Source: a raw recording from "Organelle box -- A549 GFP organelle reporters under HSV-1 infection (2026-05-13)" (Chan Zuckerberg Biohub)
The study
Live A549 human lung adenocarcinoma cells, each well carrying one GFP-tagged organelle marker, were left uninfected or given mCherry-tagged herpes simplex virus 1 (HSV-1) at MOI 3 and imaged on a spinning-disk confocal. The collection allows different organelles to be compared with and without virus.

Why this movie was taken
It is one of 16 infected fields from well C2 with the microtubule marker; 8 uninfected fields come from well D2. Fields of one well may overlap and are not independent replicates. Top left: GFP-MAP4 (microtubules), a maximum projection that may not span the whole cell depth. Top right: label-free phase, one plane. Bottom left: the virus's mCherry, which fills infected cells, one plane. Bottom right: Hoechst (DNA), one plane. There are 8 frames, at 0, 3, 6, 9, 12, 15, 18 and 21 h after virus was added; cells can move, divide or detach unseen between frames. Scale 0.352 µm per pixel. Contrast is fixed across the movies; fluorescence is shown with gamma 0.7 and the brightest parts can saturate. Bleaching, drift and focus were not corrected.

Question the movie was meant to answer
Do the microtubules, cell shape, nuclei and viral mCherry signal change over 21 h after virus is added, and if so, when and in which cells?

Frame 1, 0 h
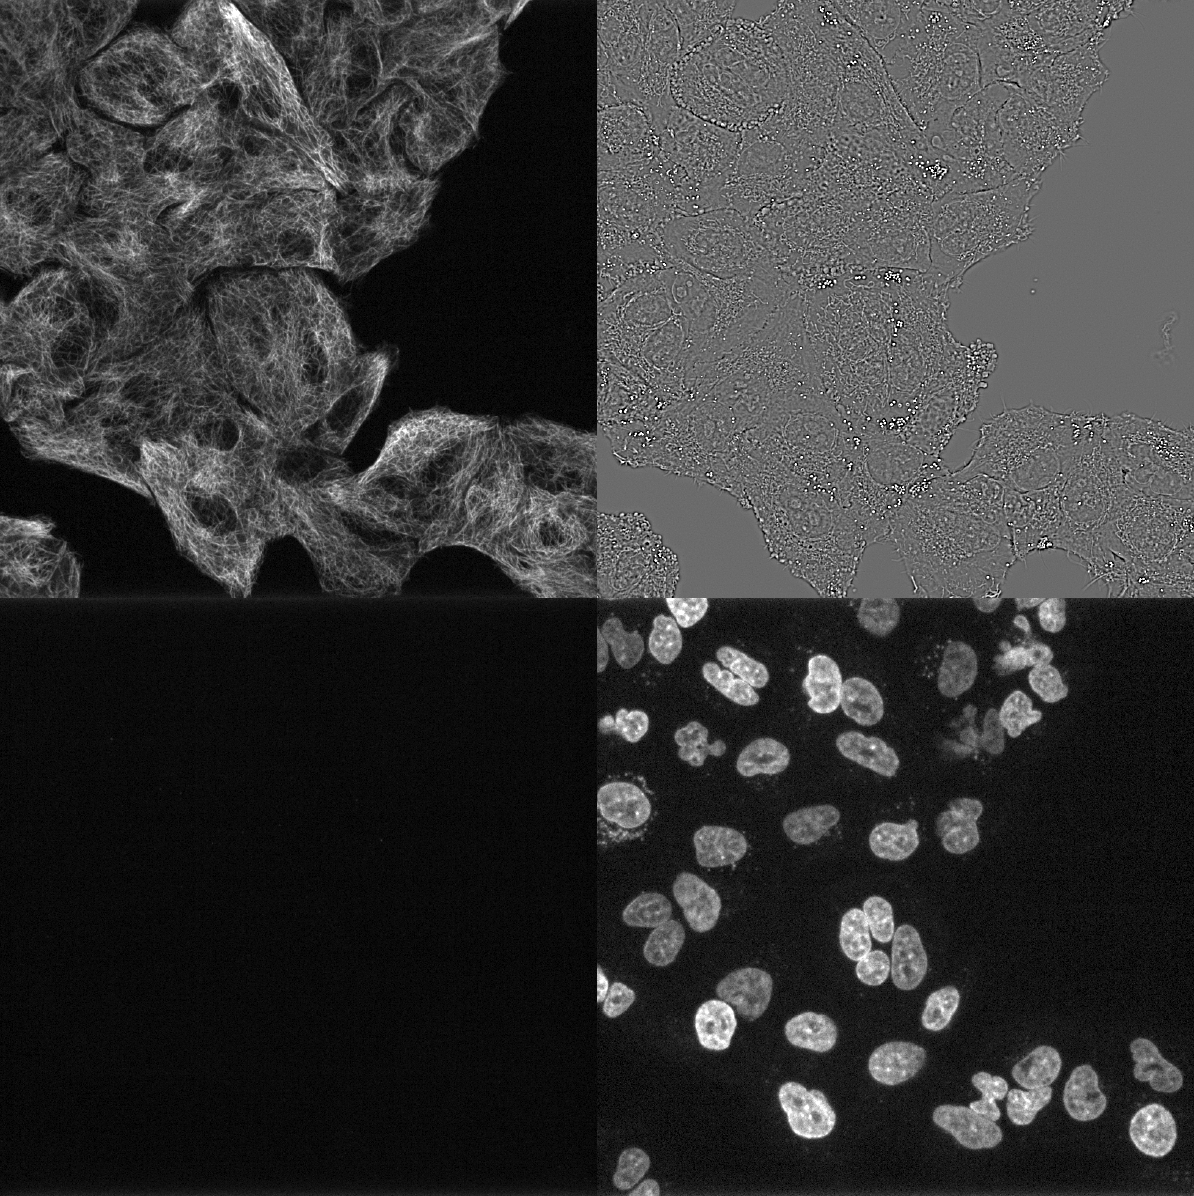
These A549 lung carcinoma cells form a flat epithelial sheet with free edges, and each cell is spread by a dense microtubule network. MAP4 binds along microtubule walls, so GFP-MAP4 reports the lattice that carries vesicles, positions organelles and supports cell shape. Here it shows fine, intact filaments woven around darker nuclear regions, with denser parallel bundles in some elongated cells and along some margins. No obvious mitotic spindle stands out, so most cells appear to be in interphase.

HSV-1 depends on this network: in other work, incoming capsids ride dynein along microtubules to the nucleus, where viral DNA is transcribed and replicated, and later infection disrupts the network and rounds the cell. The experiment asks whether that sequence unfolds here, and in which cells.

The cells are still at baseline. They have essentially no mCherry, as expected before viral genes have been expressed; this does not tell us which cells have taken up virus. Phase shows flat, adherent cells with granules. Hoechst marks mostly oval nuclei with textured chromatin and dark areas that are probably nucleoli, but several are lobed, clustered or fragmented. Those irregular nuclei predate any visible viral expression, probably reflecting the tumour line's faulty divisions, so later nuclear changes must be judged against them.

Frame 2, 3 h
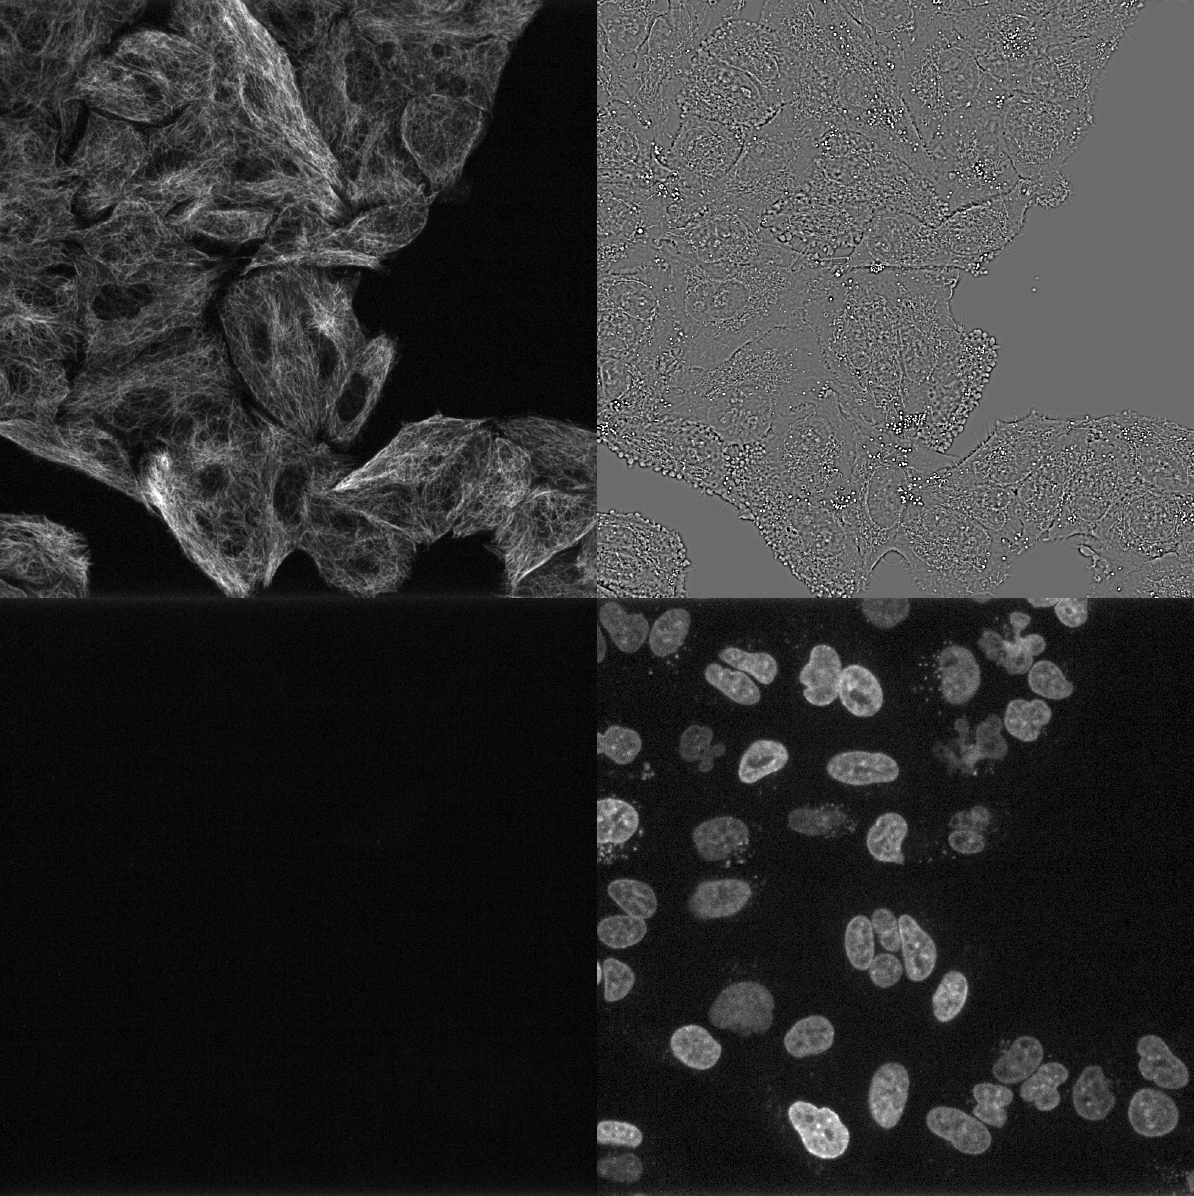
The cells have begun remodelling before any clear mCherry appears, but the sheet has not yet lost ground: it covers about 73% of the field at both 0 and 3 h. Two uninfected fields, sparser at the start, gained about 30% in covered area over the same hours, so spreading may already be held back here, although this sheet had less room to grow. MAP4-decorated filaments are still continuous, but in several cells they now run in more aligned bundles, notably along free margins and in the large central cell, which has narrowed and opened a cleft beside its neighbours. Phase shows beaded borders, but uninfected cells have these too, so they are not a sign of virus. Ordinary migration and actomyosin tension could also explain the local rearrangement.

The lack of mCherry does not mean a lack of infection: in other work, HSV-1 capsids reach nuclei and early viral genes are expressed within these hours, while a reporter must still accumulate and mature. At most there is a trace, at the detection limit, over the lower sheet and the free edge. Most nuclei keep their shapes and groupings, including the central cluster. Hoechst drops by roughly a third, against 13–17% in the uninfected fields, and many nuclei look less punctate; uneven dye loss or focus may contribute, so this is not yet evidence of viral replication compartments.

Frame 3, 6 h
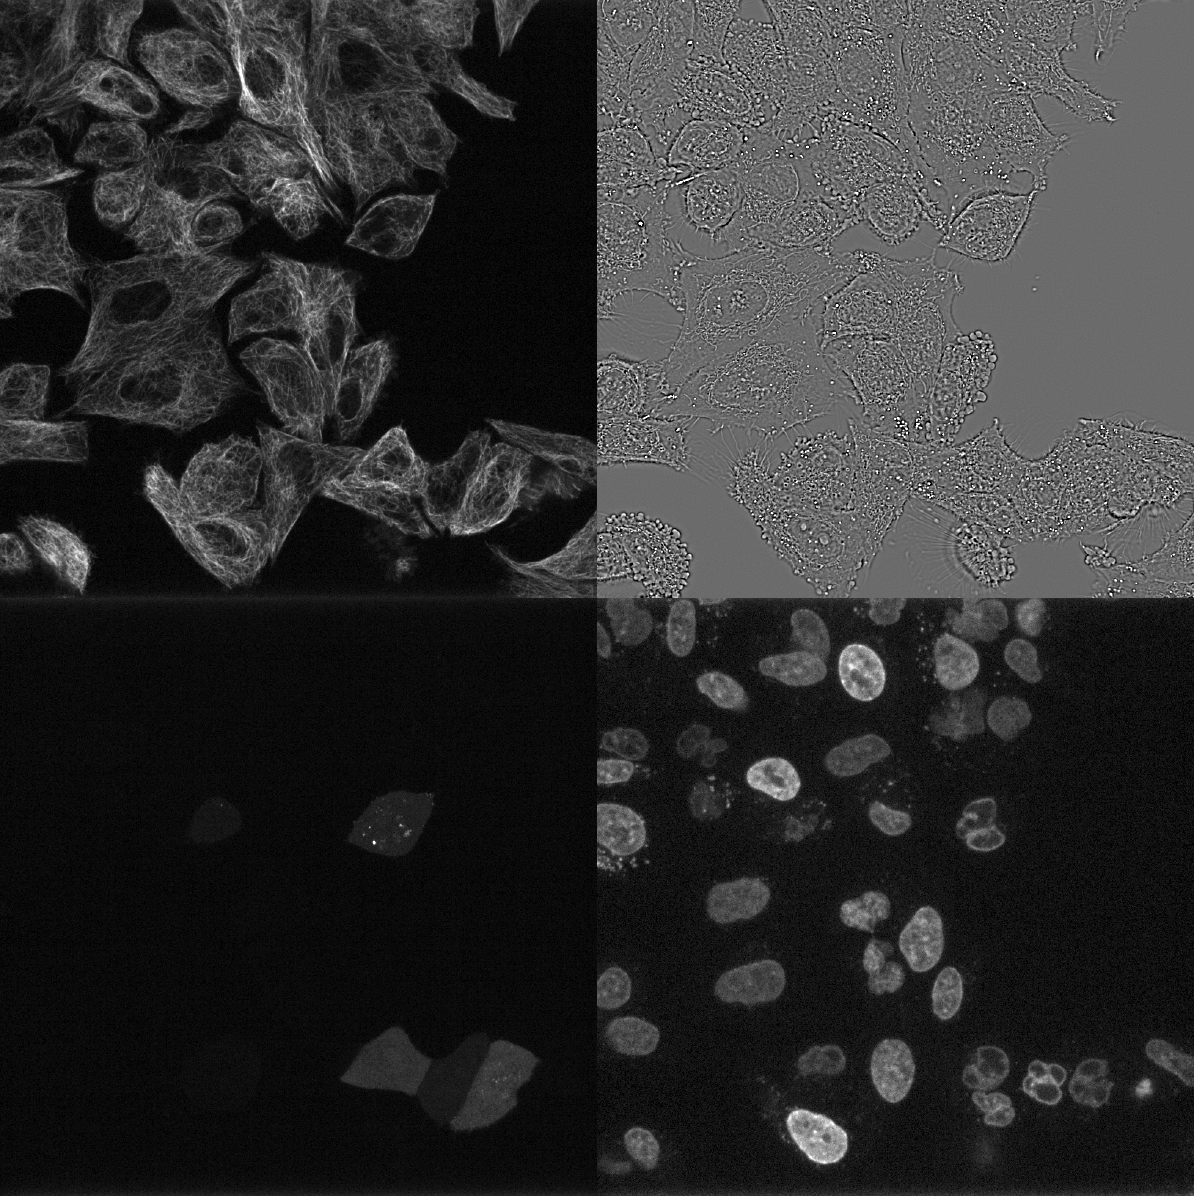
Viral gene expression has now become visible in a minority of cells, and their nuclei are reorganising at the same time. mCherry fills the spindle-shaped cell at the free edge, which also has bright puncta, and a group of neighbours in the lower sheet; a few others are barely positive. In the clearest cases, Hoechst has shifted to rims and partitions around dark interiors, a pattern that was not there at 3 h. This fits growing viral replication compartments pushing host chromatin aside, as in other HSV-1 work (PMC6832731), although no viral DNA marker confirms it. The dimmer middle cell of the lower group has the sharpest rims, so nuclear change does not simply track reporter level.

The sheet is also breaking apart: covered area falls from about 73% to 58% of the field, while two uninfected fields keep spreading. Clefts open, retraction fibres trail from edges, and compact cells curve their microtubules around the nucleus. Many of these cells lack mCherry; early infection below reporter detection is a likely cause, but unproven cell by cell. Filaments persist, which argues for rearrangement rather than wholesale depolymerisation. A cleft now cuts into the large central cell between its clustered nuclei, and a neighbour with a single oval nucleus stands out beside it.

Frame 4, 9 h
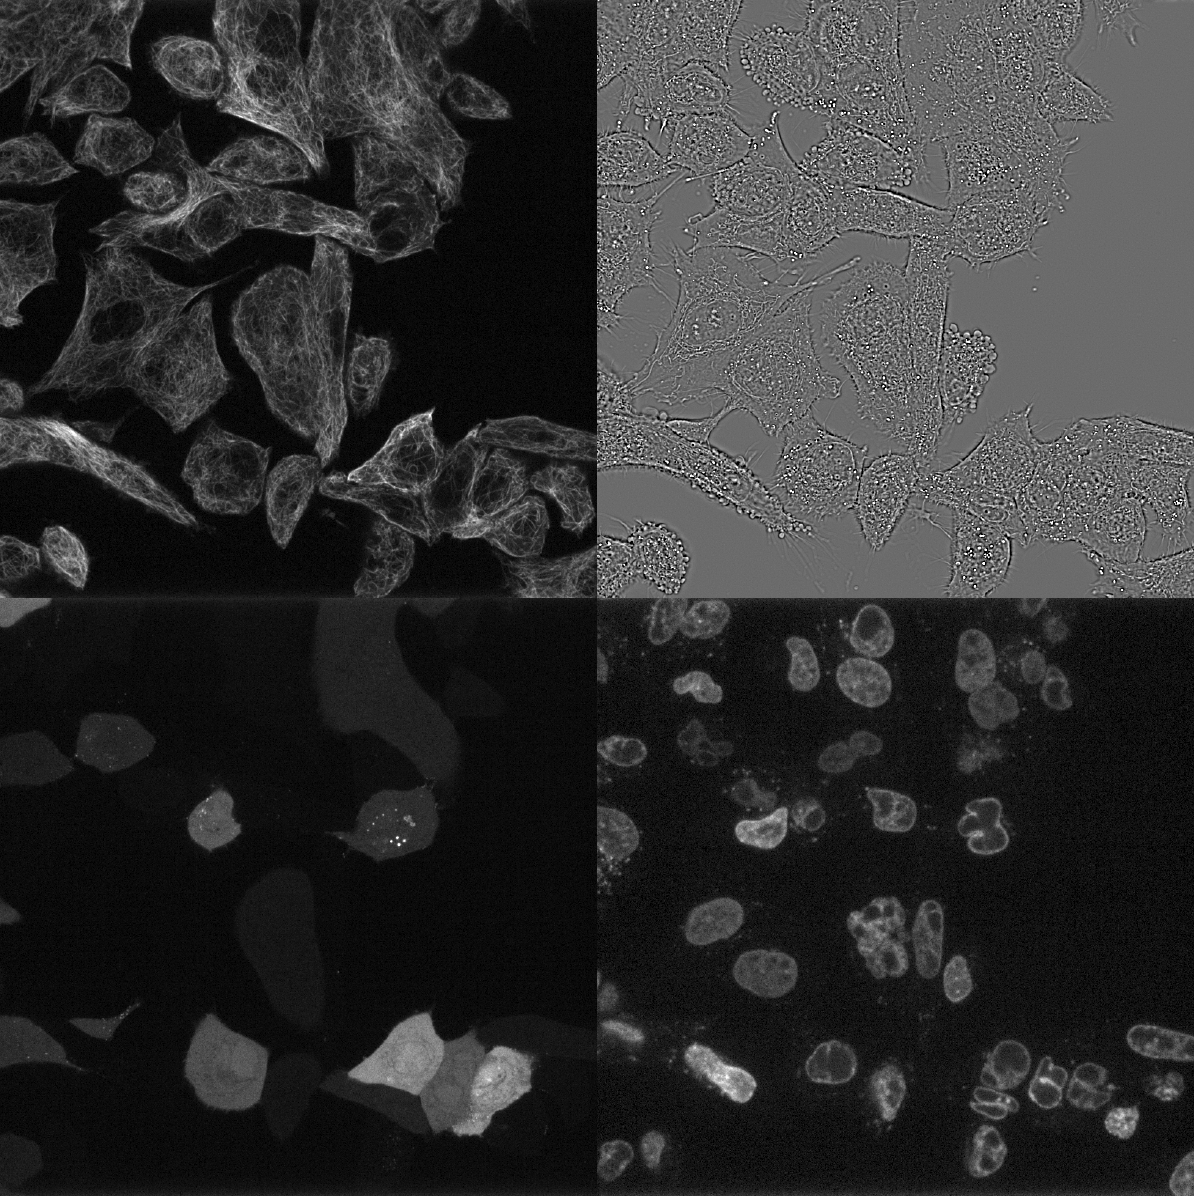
Viral gene expression has spread from about a tenth of the cell-covered area to about 40%, and has intensified in cells already positive: the lower group and the compact cell in the upper sheet are much brighter, and the free-edge cell has about doubled its diffuse signal and gained larger, brighter puncta of unknown nature. Staggered onset probably reflects unequal viral dose and cell state; these new positives need not be second-round infections.

Nuclear remodelling is spreading too. The edge cell's lobed nucleus is now a Hoechst rim around dark compartments, and a newly positive lower cell has a similar hollow nucleus. The large central cell has closed its 6 h cleft: one outline, filled evenly by faint mCherry, surrounds a packed nuclear cluster full of dark cavities. Its mCherry-negative elongated neighbour shows partitions, so chromatin displacement can apparently precede detectable reporter.

Two adjoining mCherry-negative cells remain spread, with oval, evenly stained nuclei, a useful local contrast. Microtubules persist even in the brightest cells, curving around nuclei or bundling at margins; the edge cell has broadened from a spindle, and its network looks sparser. Parallel bundles run in two elongated cells without mCherry as well as in a positive one beside them in the lower sheet, so bundling alone does not identify infection.

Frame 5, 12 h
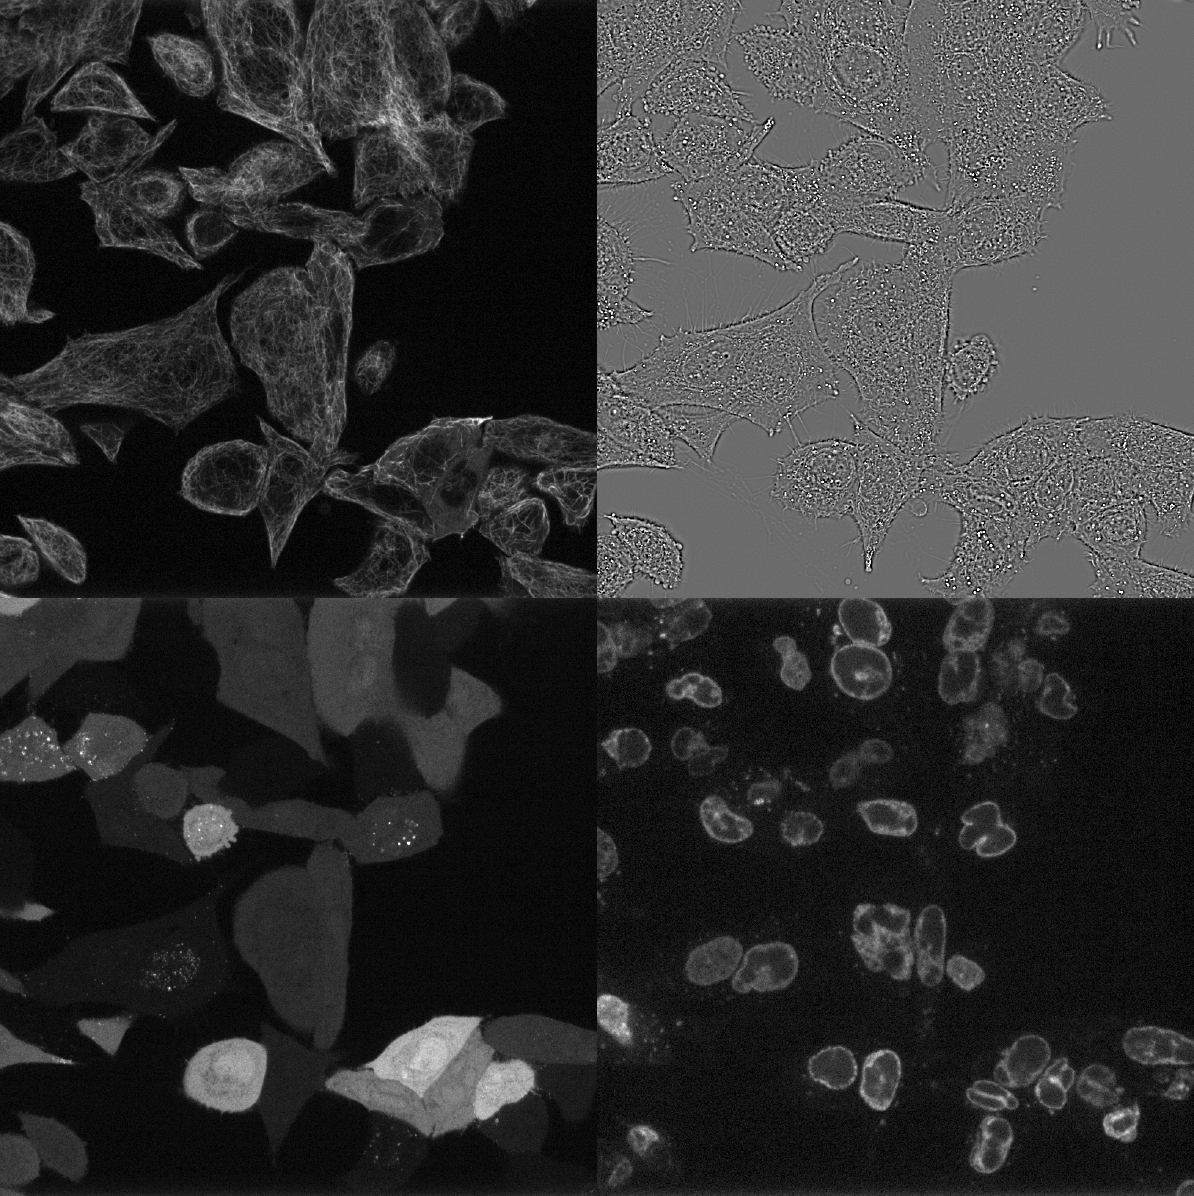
Viral gene expression now involves most of the sheet, almost 90% of its area, including the broad upper cells, and the bright early positives keep brightening while the free-edge cell has levelled off. The elongated neighbour of the large central cell, whose nucleus was partitioned before any clear mCherry, has turned positive, supporting chromatin displacement ahead of visible reporter. Many nuclei are now thin Hoechst rims around dark interiors, including a large upper nucleus that was evenly stained at 9 h, as expected if replication compartments are expanding.

The local contrast is weakening: the two spread neighbours now appear as one large cell with two touching nuclei and the same faint mCherry level on both sides. They may have fused, as some HSV-1 strains make cells do (PMC10675736), or have been binucleate or overlapping. The right nucleus has begun to hollow, and fine mCherry puncta lie over it rather than over the left, so they may be nuclear, though one plane cannot exclude material above or below.

The middle cell of the lower group, which had sharp nuclear rims by 6 h, has largely lost its filaments to a diffuse MAP4 haze. Uninfected mitotic cells show such haze too, but this nucleus is hollow, not condensed. Microtubules may be depolymerising, or MAP4 detaching from them. Elsewhere the lattice persists, and in the rounded bright cell nearby it follows the margin, so collapse is not tied simply to mCherry level.

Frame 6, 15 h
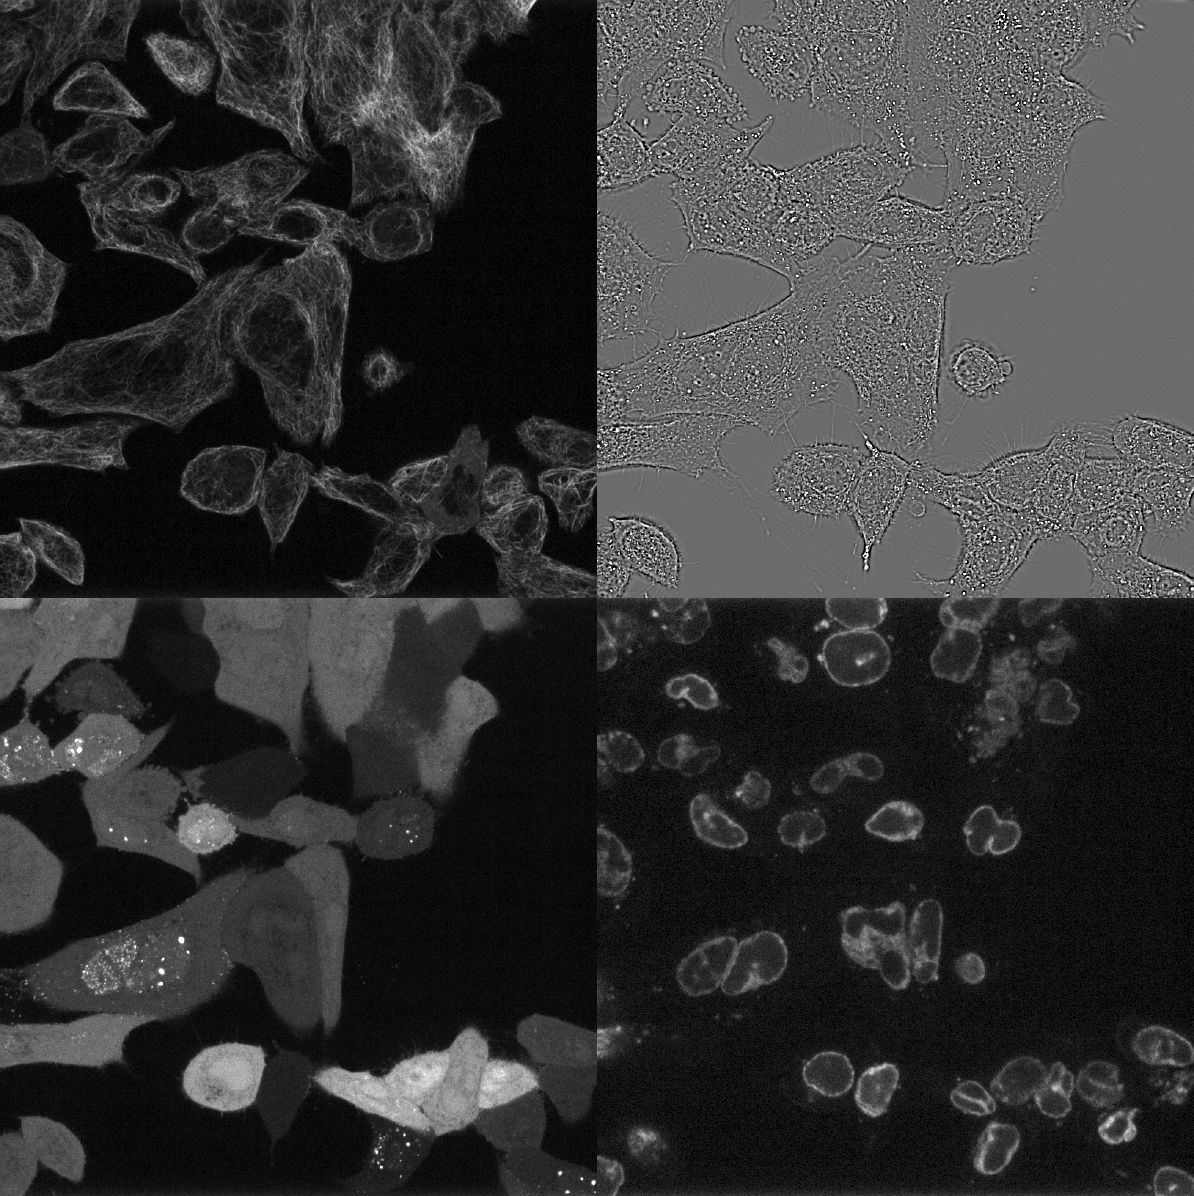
Late infection is now advancing almost everywhere, but at unequal rates; nearly all of the cell-covered area is mCherry-positive. The broad upper cells keep brightening. The elongated cell beside the large central one has pulled ahead, to about twice its level from only slightly brighter at 12 h. The large spread cell has gained diffuse mCherry and many more puncta, and both of its nuclei are now hollow, as expected if replication compartments have filled them. Its left nucleus, almost free of puncta at 12 h, is now packed with fine ones, while fewer and larger ones lie over the right. A nuclear location is therefore likely, although a single plane cannot prove it.

Microtubule loss remains selective. The hazy lower cell has narrowed without regaining filaments, and a puncta-rich cell in the upper sheet has newly faded to dim haze. Most others retain filaments, often ringing the nucleus. At the free edge of the upper sheet the opposite happens: filaments in a mCherry-positive process are packing into a dense bundle, probably as it contracts. The spread cell has even closed its cleft with the central cell, so infected cells can still extend. A small, blebbing round cell lacks mCherry, so its rounding cannot be assigned to virus.

